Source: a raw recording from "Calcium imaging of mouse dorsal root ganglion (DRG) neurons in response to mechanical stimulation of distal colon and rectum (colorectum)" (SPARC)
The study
The authors image whole dorsal root ganglia (DRGs), ex vivo and still connected to the colorectum, to characterise how colorectal afferents respond to mechanical and chemical stimuli and where their cell bodies lie. VGLUT2-Cre mice crossed with Ai95D express the calcium sensor GCaMP6f (brighter when calcium rises) in VGLUT2 sensory neurons.

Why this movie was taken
It is one of many recordings across ganglia, mice and stimuli, not chosen for what it shows. It films the L1 DRG of a female, 21.7 weeks, zymosan group. The stimulus, inferred from the file name, is probably graded colorectal distension (15 to 60 mmHg steps); onset times are not recorded. "Lyr2" is not explained. Widefield. Top: fluorescence as deposited, reduced in size. Bottom: the same field, aligned, showing each spot's rise over baseline relative to its surroundings (black none, white 4%), lightly smoothed. Field-wide changes are hidden there; focus shifts, movement or debris can light it up, and rings or crescents are probably dust. 175 frames, 0 to 34.8 s, one in 12 of 2100 kept, so brief events can be missed. Scale not recorded. Only a small share of the neurons serve the colon.

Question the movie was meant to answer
Do any neurons in this ganglion change fluorescence during the recording, and if so which, when and for how long?

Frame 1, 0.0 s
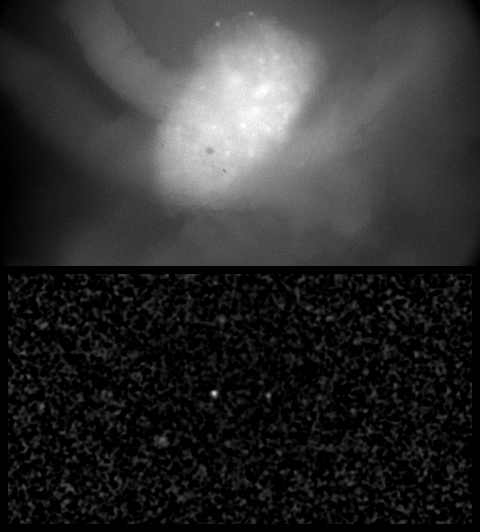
The L1 dorsal root ganglion holds the cell bodies of sensory neurons whose axons split, one branch running to peripheral tissue and one to the spinal cord. It appears here as a bright oval packed with round somata, with paler nerve or root trunks joining it. VGLUT2 neurons carry GCaMP6f, so single cells stand out against a haze of out-of-focus neurons in this widefield view.

In colorectal afferents, stretch of the gut wall is known to open mechanosensitive channels in the endings. Spikes travel to the ganglion and, where they invade the soma, open voltage-gated calcium channels, so GCaMP6f brightens quickly and fades over about a second or longer as calcium is cleared. The probable stimulus is graded distension, in an animal from the zymosan group; zymosan is used elsewhere to sensitise colonic afferents. Few L1 neurons serve the colon, so sparse responses are expected.

Most of the ganglion is quiet relative to baseline. One compact soma-sized spot mid-ganglion is clearly raised and a second, nearer one flank, weakly so; both coincide with bright somata. They may already hold raised calcium, from ongoing firing or an earlier stimulus, but one frame cannot exclude a focus shift or slow decline. A fainter patch at the ganglion's margin is uncertain.

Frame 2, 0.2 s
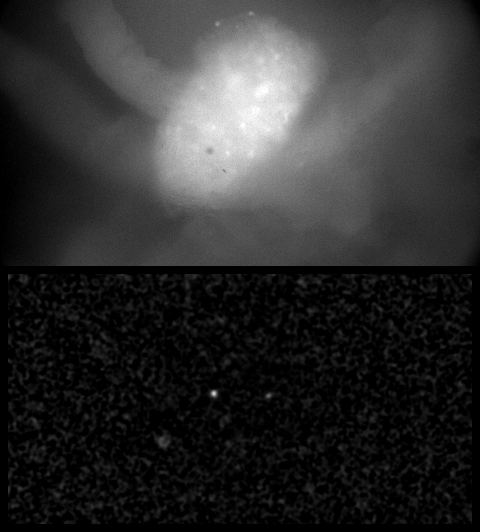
No further neuron joins in over this fifth of a second, and the two raised somata hold their level: the mid-ganglion cell stays clearly above baseline and the one nearer the flank stays weakly so, both in the same places. Because each signal persists while the surrounding speckle reshuffles, neither is single-frame noise. Holding steady is what a soma with elevated calcium would do, since GCaMP6f and calcium clearance are too slow for much decay in 0.2 s, but a slow decline in baseline or a small focus offset would look the same. A clear fall or a renewed rise later would help to tell these apart.

The faint patch at the ganglion's margin also persists. It is about twice as wide as the two compact spots, which a larger or deeper, blurred soma could produce, but no distinct bright cell lies beneath it and it sits on the steep edge of the tissue. A weakly active neuron and slight edge movement therefore both remain possible. Nothing here marks a stimulus onset.

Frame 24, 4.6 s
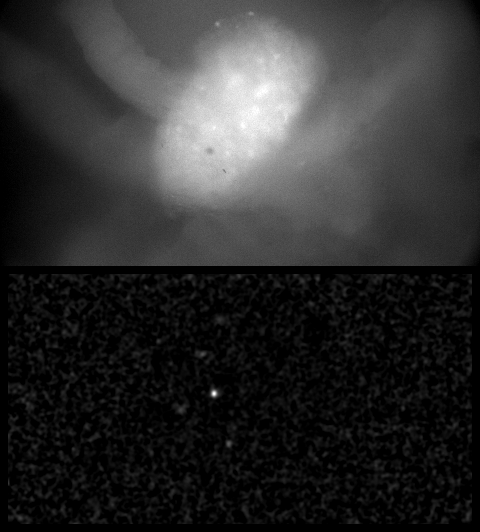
The small signals now part ways, which suggests separate neurons rather than a whole-ganglion shift. The mid-ganglion soma stays raised and, after a dip near 2.4 s, strengthens modestly, which argues against a simple slow decline. It is probably still firing, with calcium entry outpacing clearance.

The flank soma instead fades into the speckle by the end, as expected if firing stopped and pumps and buffers cleared its calcium.

A third, compact spot toward the ganglion's lower end rises from a faint level between about 1.2 and 2.0 s, holds near 4% until 2.8 s and has lost about half its gain by 4.6 s. This rise and slower decay fits a brief calcium transient. It lies beside a dark speck with no obvious bright soma beneath, but it has no matching dark edge and the ganglion moves negligibly, so movement is an unlikely cause.

Weaker signals also outlast the flicker: a compact spot on the upper flank is raised from about 0.4 s, a spot near the upper margin from about 3.6 s, and another flank spot strengthens after 4 s. These could be weakly active neurons or slow baseline drift. The margin patch fades. With no onset time, none of this can be tied to distension.

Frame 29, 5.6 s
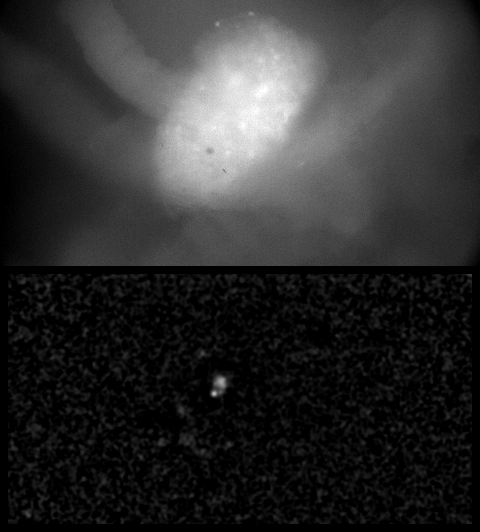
A second source of signal now switches on beside the mid-ganglion soma, probably a neighbouring neuron whose calcium is rising as it begins to fire. A faint shoulder appears on one side of the steady spot at about 5.0 to 5.2 s; the main signal then climbs from baseline at 5.2 s to nearly 5% at 5.6 s, as a broad patch reaching toward the ganglion's upper end. Most of this climb takes 0.2 to 0.4 s, fast enough for a brief, closely spaced volley of spikes.

The patch is about twice as wide as the original spot, as a larger or slightly deeper, blurred soma would be. No distinct bright cell is evident beneath it, but the ganglion as a whole stays still, so tissue movement is an unlikely cause. The original spot looks weaker at 5.6 s, but the new signal raises its surroundings, so this need not mean less calcium.

Fainter, diffuse patches also build toward the lower end. Their near-coincidence with the main rise could mean shared input, but they remain unconfirmed. The lower-end spot beside the speck keeps fading.

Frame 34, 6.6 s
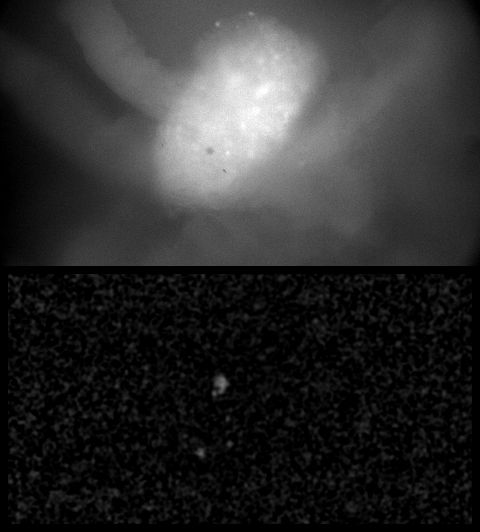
The neuron beside the mid-ganglion soma passes its peak and starts to recover. Its signal is strongest at about 5.6 to 6.0 s, then falls to about half by 6.6 s. A rise of a few tenths of a second followed by a slower fall fits a short burst of spikes, after which pumps and buffers clear the calcium. The rounded outline and a still ganglion favour a soma over tissue movement.

The original soma next to it fades steadily to a faint remnant. Its own fluorescence falls, despite the neighbour's added glow, so lowered contrast is not the explanation. Its firing has probably slowed or stopped, although a compact upper-flank spot fades at the same time, so a small local focus change is not excluded.

Another probable neuron responds near the ganglion's lower end, separate from the spot beside the speck. It rises between 5.6 and 5.8 s, about 0.2 s after the mid-ganglion neuron, becomes soma-sized, holds until about 6.2 s and is weaker by 6.6 s. So close a timing could reflect shared input or coincidence. The diffuse patches around it largely vanish and remain unconfirmed, while the spot beside the speck persists faintly.

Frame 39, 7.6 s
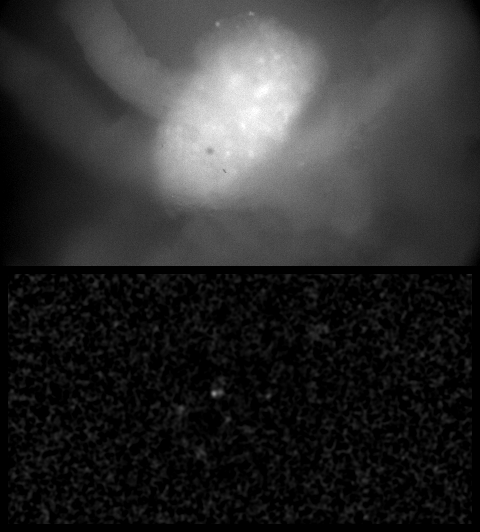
The neuron beside the mid-ganglion soma completes most of its recovery, dimming steadily from a broad patch at 6.6 s to a faint remnant at 7.6 s. With a rise of a few tenths of a second and a decline of well over a second, this fits a short burst of spikes followed by calcium clearance through pumps and buffers.

As that glow falls, the original soma brightens again, clearest near 7.4 s. Its own fluorescence recovers by one to two per cent, so this is more than contrast returning as its surroundings dim; a brief renewal of firing is the likelier reading, within a longer decline.

The lower-end neuron fades and blurs, consistent with its calcium clearing too, and the spot beside the speck is lost in the flicker. The faint flank spot that strengthened after 4 s returns from about 7.0 s after a dip, and could be another weakly active neuron. A diffuse patch at the upper margin from 6.8 s is more probably edge movement.

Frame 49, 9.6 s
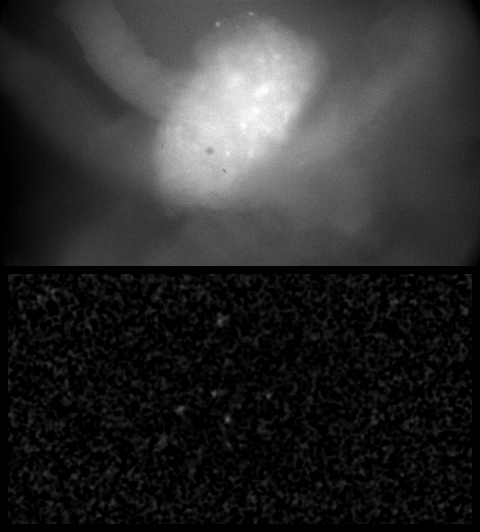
A neuron near the ganglion's lower end goes through a second calcium transient, from the same place that responded at about 5.8 s and so almost certainly the same cell. Its faint remnant brightens by 8.0 s, peaks near 8.2 s, then dims through 9.0 s and is lost by 9.6 s. A rise of about 0.4 s and a slower decay fit another short burst of spikes followed by clearance. This time the mid-ganglion cells do not rise with it, which weakens the idea of shared input.

The mid-ganglion pair instead keeps declining: two adjacent spots are still visible at 8.2 s, but only one, faint, from 9.0 s. The original soma's recovery at 7.4 s was therefore not a lasting resumption of firing.

A small soma between these regions, climbing since about 7 s, stays raised through 9.6 s over a compact bright cell, so it is probably a real, weakly active neuron. The flank spot also persists, consistent with low-rate firing or slow baseline drift. The spot near the upper margin, last raised near 4 s, returns from about 9.2 s and is still strengthening at 9.6 s.

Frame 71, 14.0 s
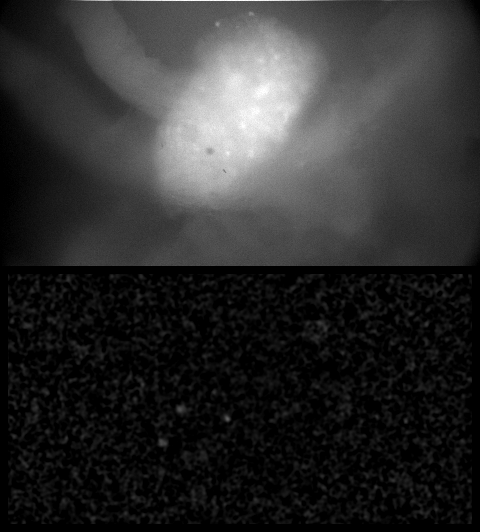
Several neurons fire intermittently and out of step, while most of the ganglion stays quiet. Toward the lower end, on the flank, a diffuse patch at 9.6 s sharpens into a soma-sized signal by 10.4 s and holds through 11.8 s. It drops to about half by 12.4 s, partly recovers near 13.0 s, dips again at 13.6 s and returns by 14.0 s. This fits a neuron firing in separate bursts, with calcium partly cleared between them.

The broader mid-ganglion neuron that fired at 5.4 s gives two small transients, peaking near 10.2 s and 11.4 s and each lasting about a second. The compact soma beside it brightens at 10.4 s, fades by 11.8 s, recovers at 12.6 to 13.2 s and is nearly gone at 14.0 s. The two share the first rise but not the second, so they are separate cells. None of these dips match those of the lower-flank cell, which argues against a shared focus shift.

The upper spot strengthens to 11.4 s and then fades over about 2 s, so it is probably a real transient. The flank neuron and the small soma over the bright cell stay raised, consistent with sustained low-rate firing or baseline drift. A broad patch at the opposite upper margin at 13.2 s is more probably edge movement.

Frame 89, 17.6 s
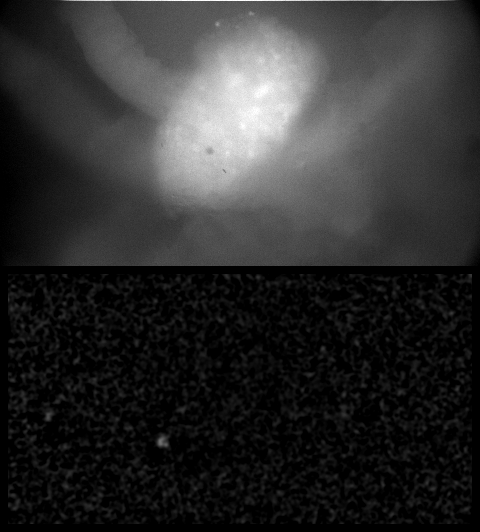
The neuron on the lower flank goes through another, stronger calcium transient. Its signal fades from 14.0 s and is lost by about 15.6 s, so the calcium clears within about 1.5 s. It returns at 16.4 s, is compact and clearly stronger by 17.0 s, and still holds at 17.6 s. A rise over less than a second fits renewed firing. The cell lies at the ganglion's edge, but the ganglion scarcely moves here, so movement is a weaker explanation.

The two cells that had stayed raised now lose much of their signal. The small soma over the bright cell weakens through 16.2 s, dips at 16.6 s, recovers partly near 17.2 s and is very faint at 17.6 s, while the flank neuron fades more slowly and is still weakly detectable. Their firing has probably slowed. The fine detail of the rest of the ganglion stays equally sharp, so a general loss of focus does not explain the fall, although these small spots could still be affected by slight local movement.

A spot appearing by 17.0 s lies well outside the ganglion and is unlikely to be a DRG neuron.

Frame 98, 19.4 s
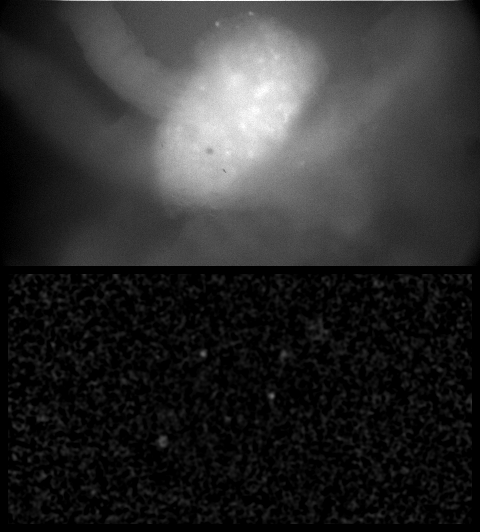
Several small somata brighten within about a second or two of each other. One over a compact bright cell on the upper flank, in the place that was raised early in the recording, climbs from about 18.0 s and is strong by 18.4 to 19.4 s. A weaker one toward the opposite flank builds from 18.0 s, and another below it from about 19.0 s, clearer at 19.4 s. Calcium entry could produce such rises. The fine detail of the ganglion as a whole is no sharper than at 17.6 s, so a general return to focus is an unlikely cause, though small local shifts could still light up spots this compact. Their staggered starts favour separate firing over one shared event.

The lower-flank neuron behaves differently: its signal holds to about 18.6 s, then dims but remains at 19.4 s. This outlasts 2 s, so probably its firing is prolonged, although edge movement remains possible. A diffuse patch beside it at 18.4 s largely fades and is unconfirmed.

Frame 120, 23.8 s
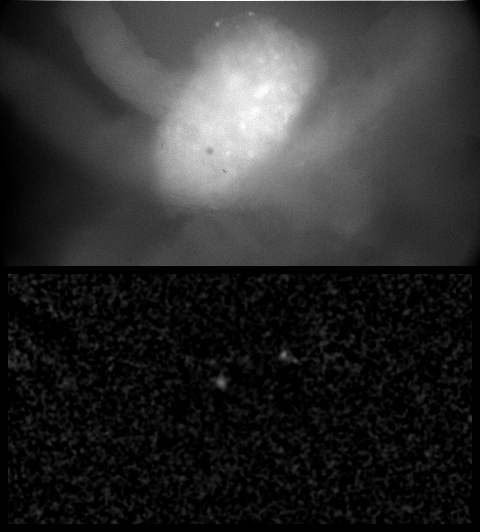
Neurons in the ganglion now diverge, each on its own time course. The small soma below the weaker flank cell strengthens by 20.4 s, dips at 20.8 s, peaks at 21.6 s, then declines with a small rebound near 23.0 s and is nearly lost by 23.8 s. The upper-flank soma has meanwhile faded by 20.8 s, with a faint rebound near 21.6 s. Bursts with partial calcium clearance between them would fit the small cell. However, so compact a spot is sensitive to slight local movement, so its identity as a firing neuron stays uncertain.

The broader mid-ganglion neuron begins a new transient, in the same place as its burst at 5.4 s: its signal is absent at 22.4 s, clear by 23.0 s and strongest at 23.6 to 23.8 s, as spikes adding calcium faster than it is cleared would produce. The weaker flank cell stays raised throughout and brightens at 23.8 s, perhaps through renewed firing.

The lower-flank neuron dims gradually and returns to baseline by about 22 s, ending its prolonged response. Patches outside the ganglion are unlikely to be DRG somata.

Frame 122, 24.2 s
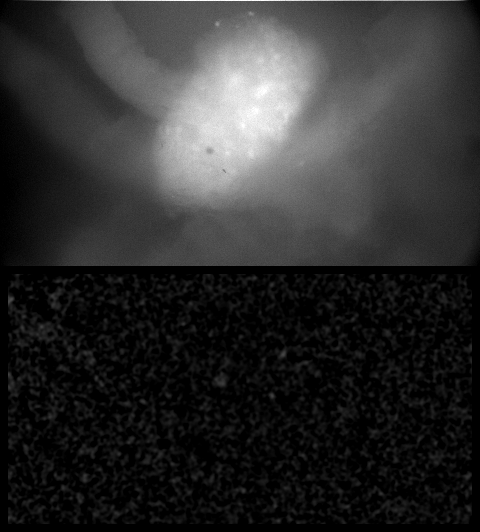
The mid-ganglion neuron has passed its peak and is recovering. Its signal falls in even steps, to about three quarters of the 23.8 s level at 24.0 s and about half at 24.2 s, a gradual decline like its earlier recovery. That fits firing that has slowed or stopped while pumps and buffers clear calcium.

The weaker flank cell also dims, a little at 24.0 s and more by 24.2 s. The ganglion itself moves very little and its fine detail stays sharp, so one shared focus change is not needed to explain both falls. Still, diffuse patches appear outside the ganglion near the attached trunks at 24.2 s, so slight movement there could have affected the flank cell, which is compact and more sensitive to it. If that signal returns at once, movement or brief renewed firing would be likelier than lasting recovery. No new neuron clearly responds.

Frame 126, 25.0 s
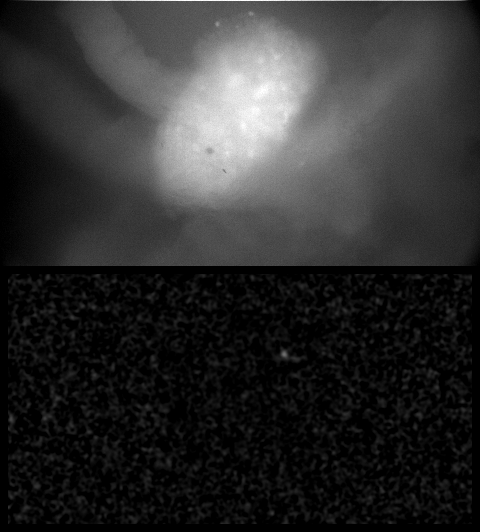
The mid-ganglion neuron finishes its recovery while the flank cell brightens again, so the two are independent. The mid-ganglion signal keeps declining, through about a third of its peak at 24.4 s to baseline by 25.0 s. From its 23.8 s maximum the whole fall takes a little over a second, as expected for calcium clearance after a transient.

The flank cell dips only briefly: its signal is weakest at 24.2 s, stronger by 24.6 s and a compact, clear spot from 24.8 to 25.0 s. Renewed firing could bring in calcium within a few tenths of a second and then keep pace with clearance. However, the dip and return are quicker than the other recoveries in this ganglion, and patches outside it fade over the same time, so slight local movement remains a possible cause. The rest of the ganglion is no sharper than before, which argues against general refocusing.

No other neuron joins in, and most of the ganglion stays quiet.

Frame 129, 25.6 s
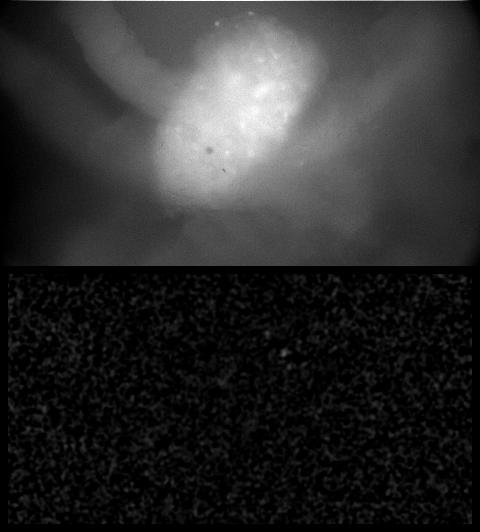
The whole ganglion jumps abruptly between 25.4 and 25.6 s, by less than a tenth of a soma signal's width, with the surrounding tissue. A pull transmitted from the tissue is a possible cause. A jump of the same size and direction occurs at 25.2 s in the other distension recording of this ganglion, but not in its two shear-flow recordings, so a strong distension step may be starting here; similar experiments used 5-s pressure steps [PMC6513768]. Without a pressure record this is a guess.

The mid-ganglion neuron starts to brighten faintly at about the same time, from near baseline at 25.2 s to a weak signal at 25.6 s. Renewed firing is possible, but it is not yet clear of the speckle.

The flank cell dims from 25.0 to 25.4 s, before the jump, and gains slightly at 25.6 s. Firing may have slowed, with clearance outpacing entry, but short streaks appear beside it, so local movement is also possible. No other neuron clearly joins.

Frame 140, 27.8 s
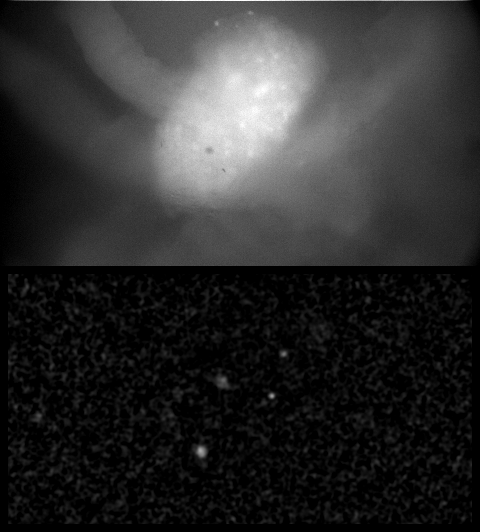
A neuron near the ganglion's lower end fires strongly: its soma-sized signal is barely above baseline at 27.4 s and the strongest in the ganglion by 27.8 s, still climbing. Spikes arriving in close succession could load calcium this fast. It lies in the same place as the cell that responded at 5.8 and 8.2 s, so it is very probably the same neuron. The ganglion holds its displaced position without a further jump, so movement does not explain the rise, and the delay of nearly 2 s after the displacement does not suggest a direct response to it.

The mid-ganglion neuron also becomes active again. It rises from the moment of the displacement, is clear by 26.0 s, strongest near 27.2 to 27.4 s and weaker at 27.8 s. This build-up over more than a second fits repeated spikes outpacing clearance, possibly driven by a distension step, although the same cell has fired without any displacement.

A very compact spot below the flank cell, probably the small soma lost at 23.8 s, returns just after the displacement, peaks near 27.2 s and then dims. Its size and timing leave it suspect as movement. The flank cell fades by 26.8 s and recovers by 27.8 s. The diffuse upper-margin patch is probably edge movement.

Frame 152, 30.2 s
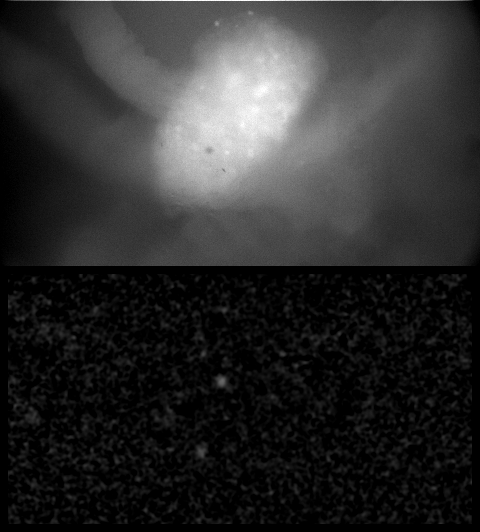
The lower-end neuron completes most of the clearest calcium transient so far. Its soma climbs from near baseline at 27.2 s to almost 8% above it at about 28.4 s, falls to half by 29.2 s, pauses until 29.6 s and is down to roughly a quarter at 30.2 s. A rise of about 1.2 s followed by a slower decay fits a dense train of spikes, after which pumps and buffers clear the calcium; the pause suggests a few late spikes. The smooth, soma-sized signal and its independence from the other cells make movement unlikely. No distinct bright soma lies beneath it, as expected if resting calcium is low or the cell sits deeper.

The mid-ganglion neuron stays raised, strongest near 28.8 s and with a dip at 29.4 s, so it probably keeps firing. The very compact soma below the flank cell strengthens at 29.0 to 29.4 s but is nearly lost by 30.2 s, when the flank cell also dims. Two further signals emerge: a tiny spot above the mid-ganglion cell, on the upper-flank soma active near 19 s, is clearest at 29.6 to 29.8 s, and a faint spot near the upper margin appears from 29.6 s.

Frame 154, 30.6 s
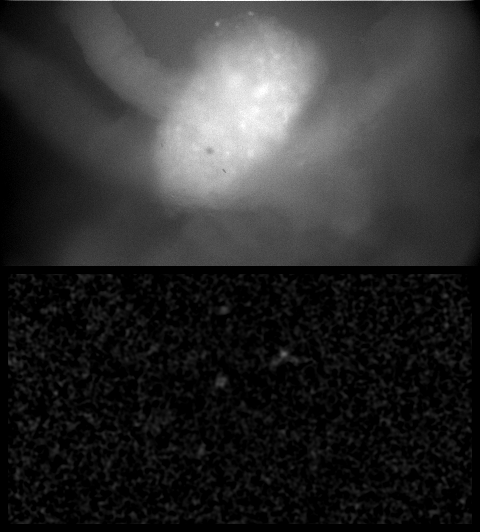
The whole ganglion springs back toward its earlier position between 30.2 and 30.6 s, ending a displacement that lasted about 4.8 s. That length is close to the 5-s pressure steps used in similar experiments [PMC6513768], which supports, without proving, release of a distension step.

The signal beside the flank cell strengthens during the return and is the strongest spot at 30.6 s. It has short arms rather than a round soma outline, so this gain is best read as movement of neighbouring bright cells past one another, not new firing.

The lower-end neuron continues to recover, from about a quarter of its peak at 30.2 s to a little less at 30.6 s. That gradual tail fits clearance by pumps and buffers, with no sign of a new burst. The mid-ganglion neuron dims steadily from 30.2 s, so its firing is probably slowing, and its fall is smooth rather than a jump with the tissue.

A faint spot near the upper margin becomes slightly clearer but is unconfirmed.

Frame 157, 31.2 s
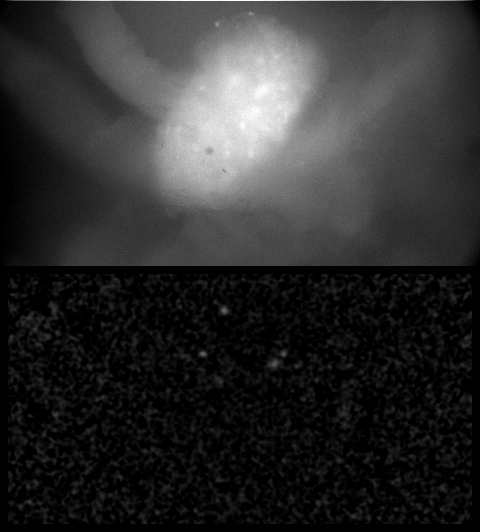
The mid-ganglion neuron winds down from its long active period, probably because firing has stopped and calcium is now being cleared. Its signal fades smoothly, from about half its 30.2 s level at 30.8 s to a faint remnant at 31.0 to 31.2 s, while other spots gain, so a general loss of focus does not explain the fall.

The signal beside the flank cell does not behave like one firing soma. Its arms lengthen at 30.8 s, just after the tissue springs back, then shrink, leaving two small weaker spots beside bright cells by 31.2 s. That favours brief tissue movement, although two adjacent, weakly active neurons remain possible.

The compact soma on the opposite, upper flank returns by 31.0 s and strengthens, over a small bright cell. The rest of the ganglion is not visibly sharper, so general refocusing is a weak explanation, but the tissue has just moved and local realignment is possible. The upper-margin spot strengthens steadily and rounds up over the same time, as a neuron beginning to fire would, and it had begun to brighten before the tissue returned, which makes movement a less complete explanation. The lower-end neuron is almost back at baseline.

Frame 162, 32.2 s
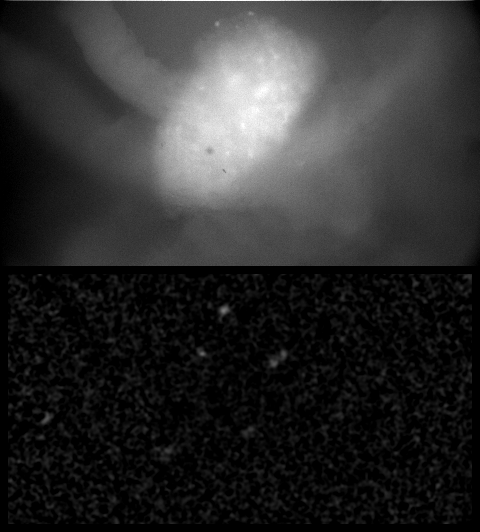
The neuron near the upper margin is now more convincingly active. Its signal holds for the whole second and becomes slightly broader and stronger by 32.2 s, as expected if continued spiking keeps calcium entry ahead of clearance. The ganglion is stationary and its fine detail equally sharp over this second, so neither movement nor refocusing explains the sustained rise well.

The compact soma on the upper flank stays raised to 32.0 s and dims slightly at the end, so weak firing and a small local change in position both remain possible. The two spots beside bright cells on the opposite flank nearly vanish at 31.6 to 31.8 s and return together by 32.0 s. Such paired changes favour slight local movement over two neurons bursting in step.

A diffuse patch at the lower margin from 31.8 s is probably edge movement, though renewed lower-flank firing is possible. The mid-ganglion neuron keeps only a faint remnant, and the lower-end neuron is at baseline.

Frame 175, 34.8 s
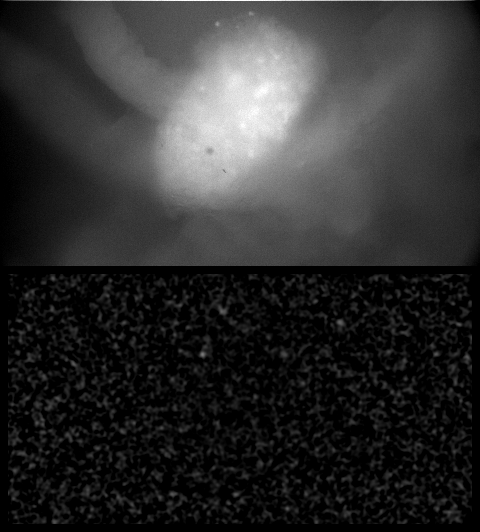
The neuron near the upper margin reaches its peak at about 32.4 s and declines only slowly, still at about two thirds of that peak at 34.6 s. This fits prolonged spiking better than one short burst. It is weaker at 34.8 s, but speckle strengthens across the whole field in that last frame, so the end of firing cannot be confirmed.

The compact soma on the upper flank stays raised to the end, from weak firing or a lasting local offset. The paired spots on the opposite flank shrink to one small spot by 33.0 s, which is faint at 34.8 s. The diffuse lower-margin patch peaks near 33.0 s and is gone by 34.0 s, without a soma outline, so edge movement remains likelier. A faint flank spot from 33.6 to 34.4 s lies where a flank neuron stayed raised for much of the first half, so it may be that cell again.

Overall, a few neurons are probably active intermittently and out of step, most clearly the lower-end cell from 27.2 s. The tissue displacement from 25.6 to 30.4 s may mark a distension step, and the mid-ganglion neuron's activity spans it, but without a pressure record no response can be assigned to distension.

